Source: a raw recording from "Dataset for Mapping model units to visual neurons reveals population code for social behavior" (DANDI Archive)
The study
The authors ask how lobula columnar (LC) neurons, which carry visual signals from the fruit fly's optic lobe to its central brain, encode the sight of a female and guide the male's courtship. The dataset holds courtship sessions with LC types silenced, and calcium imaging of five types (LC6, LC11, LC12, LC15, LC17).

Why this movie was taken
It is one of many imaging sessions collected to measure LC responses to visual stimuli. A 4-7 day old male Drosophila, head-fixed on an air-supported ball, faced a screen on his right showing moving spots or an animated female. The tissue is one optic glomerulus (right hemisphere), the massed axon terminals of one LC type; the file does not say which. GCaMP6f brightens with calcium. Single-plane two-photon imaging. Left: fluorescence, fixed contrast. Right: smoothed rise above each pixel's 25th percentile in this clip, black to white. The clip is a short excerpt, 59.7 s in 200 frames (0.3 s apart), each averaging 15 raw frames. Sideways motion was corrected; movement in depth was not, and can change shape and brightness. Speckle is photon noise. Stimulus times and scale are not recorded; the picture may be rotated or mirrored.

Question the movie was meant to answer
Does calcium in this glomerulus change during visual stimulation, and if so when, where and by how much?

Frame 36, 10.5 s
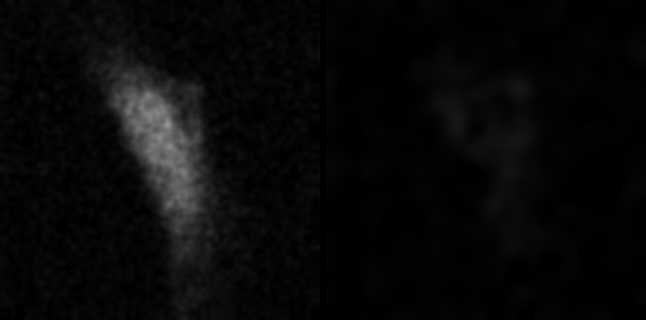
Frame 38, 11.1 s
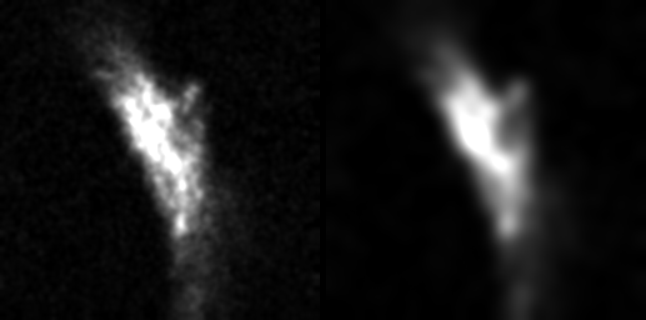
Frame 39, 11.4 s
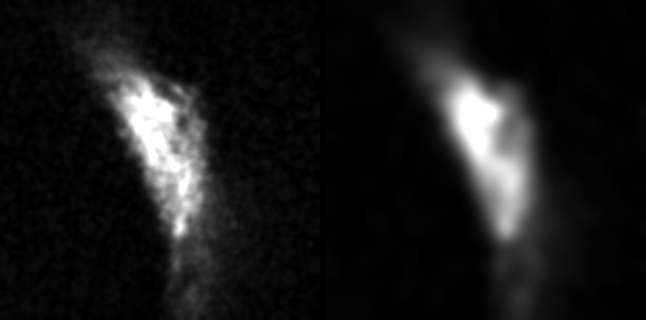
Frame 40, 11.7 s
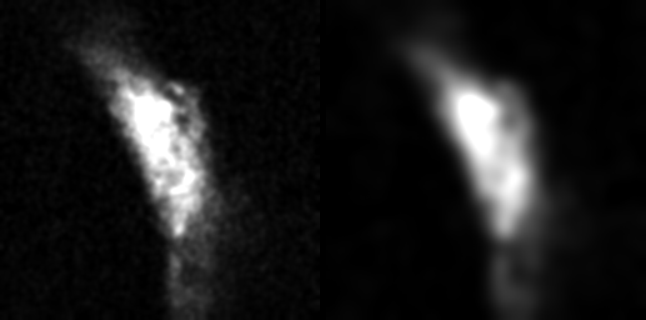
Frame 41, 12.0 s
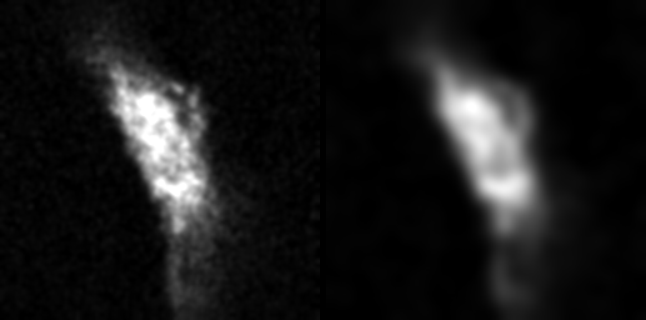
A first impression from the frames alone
One steep, plateaued, population-wide calcium response in a minute that is otherwise almost silent. Frames show a faint rise at 10.5 s, at least a doubling of core fluorescence by 10.8 s, a saturated plateau to 11.7 s, and rest by about 14.1 s. Every later rise is at most about a quarter as large. The steep start, plateau and shared ending look more like a gated or thresholded population event than graded responses to a series of stimuli. Established: LC types are feature-selective, may adapt, and may be modulated by behaviour. Inference: either one preferred stimulus was shown, or later drive was suppressed by adaptation or state.

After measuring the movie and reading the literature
One strong visual response in a quiet minute
In one fly, a bundle of visual nerve endings brightened strongly once for about a second and a half in a quiet minute, which is probably an ordinary selective response to a stimulus, although the stimulus log is missing so the cause is untested.

The cause of this event is untested: the clip carries no stimulus times, no ball record and no LC type, and later rounds of the session are not available here.

What is seen is one real, strong response in one fly. Core fluorescence doubles within a frame, peaks at about 2.5 times baseline at 11.7 s and is back by 14.1 s; the next event is 26% as large. All 138 tissue blocks take part. Background light, sideways position and the resting texture are steady, and almost no block dims faster than the indicator allows (1 of 1,020 steps), so calcium is the simplest source.

The reading as a gated, plateaued event does not hold up. Part of the plateau is display clipping: up to 39% of core pixels are at the ceiling, and unclipped tissue on average climbs until frame 40. This is not uniform, since 36 of 102 unclipped blocks peak earlier. The estimated input lasts about 1.5 s and then stops. The blocks that are brightest change during the event: the maps for frames 37 and 41 correlate at 0.17, although single maps are reliable. I infer that different axons are active at different moments, as when an object moves or grows across receptive fields. Two facts do favour a shared event: every block rises, and 93 of 102 fall together.

The protocol makes isolation unsurprising. Each sequence was shown once per round in random order, and only 27 of 45 combinations of LC type and stimulus counted as responsive. Against my preferred reading, the small events carry a weak 10 s rhythm (p = 0.02), matching the period of the repeated female sequences, and there is a rise of about 0.1 near 22.2 s. A female sequence that adapted almost completely is therefore possible, though any copy at +10 or +20 s is a tenth of the peak or less.

Excerpting matters: this is one minute of about 37. Among five other movies, one has a top event more than twice its nearest rival, two come close and two do not; none matches the size. They may be other LC types.

The nearest known work is Turner et al., who describe large single-trial gain changes and walking suppression in these glomeruli; Wu et al. describe LC selectivity. Nothing new is established. Ordinary selectivity is most likely, at about 68%. Aligning this event to the stimulus log and checking the same stimulus in later rounds would settle it.

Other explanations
1. First presentation, then strong adaptation (about 15%). For: the paper mentions adaptation across repeats; the clip starts only 42.8 s into the recording (frame 2140 at 50 Hz); the weak 10 s rhythm and the small rise near 22.2 s. Against: largest values are 0.15 in the +10 s window and 0.06 at +20 s, about a tenth or less of the peak, so adaptation would need to be nearly complete; the 52.8 s map differs, though its reliability is modest. Needs later rounds; not available.
2. Later drive suppressed by walking or state (about 10%). For: Turner et al. report walking suppression in LC11, LC12 and LC15 and shared trial-to-trial gain, with some trials failing. Against: nothing measured here; LC6 and LC17 were not significantly affected there. Needs the ball record.
3. Gated or thresholded population event (about 4%). For: 138 of 138 blocks rise, 93 of 102 end together. Against: input is sustained rather than all-or-none, block maps change (0.17 for frames 37 v 41), events of 0.14-0.41 occur in the same clip.
4. Depth or light artefact as main cause (about 3%). Against: steady background, restored texture, no over-fast falls.

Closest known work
Nearest: PMC9651947, Turner et al. 2022 (opened, passages): single-trial glomerulus responses vary strongly, sometimes fail, share gain, and some types are suppressed by walking. Here only one glomerulus, without behaviour or stimulus times.
PMC11136655 (opened): same recordings, responses averaged over repeats and flies, adaptation noted; this single event not described in the passages read.
PMC5293491, Wu et al. 2016 (opened, passages): selective LC6 and LC11 calcium responses; localised stimuli give responses throughout a glomerulus cross-section without clear retinotopy.
PMC7744102 (opened, passages): about 30% of putative LC6 spatial maps inside the glomerulus are focal, at most about 20 degrees, which fits changing active pixels.
Left as new: nothing established; only this untimed single example.

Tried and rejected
Light leak (background flat). Sideways motion (about 1 px). A uniform plateau, but also a uniform ramp (29 of 102 unclipped blocks do not rise from frame 38 to 40). Depth movement by over-fast falls (1 of 1,020 block-steps). An ordered sweep was not shown: deconvolved drive maps from successive frames correlate only -0.33 to 0.33 and are biased by shared frames. My first reading that 10 s repetition is absent is narrowed: no strong copy exists, but a weak 10 s rhythm does (only lags near 10 s were tested). Searches on repeated-stimulus adaptation in LC neurons gave nothing closer.

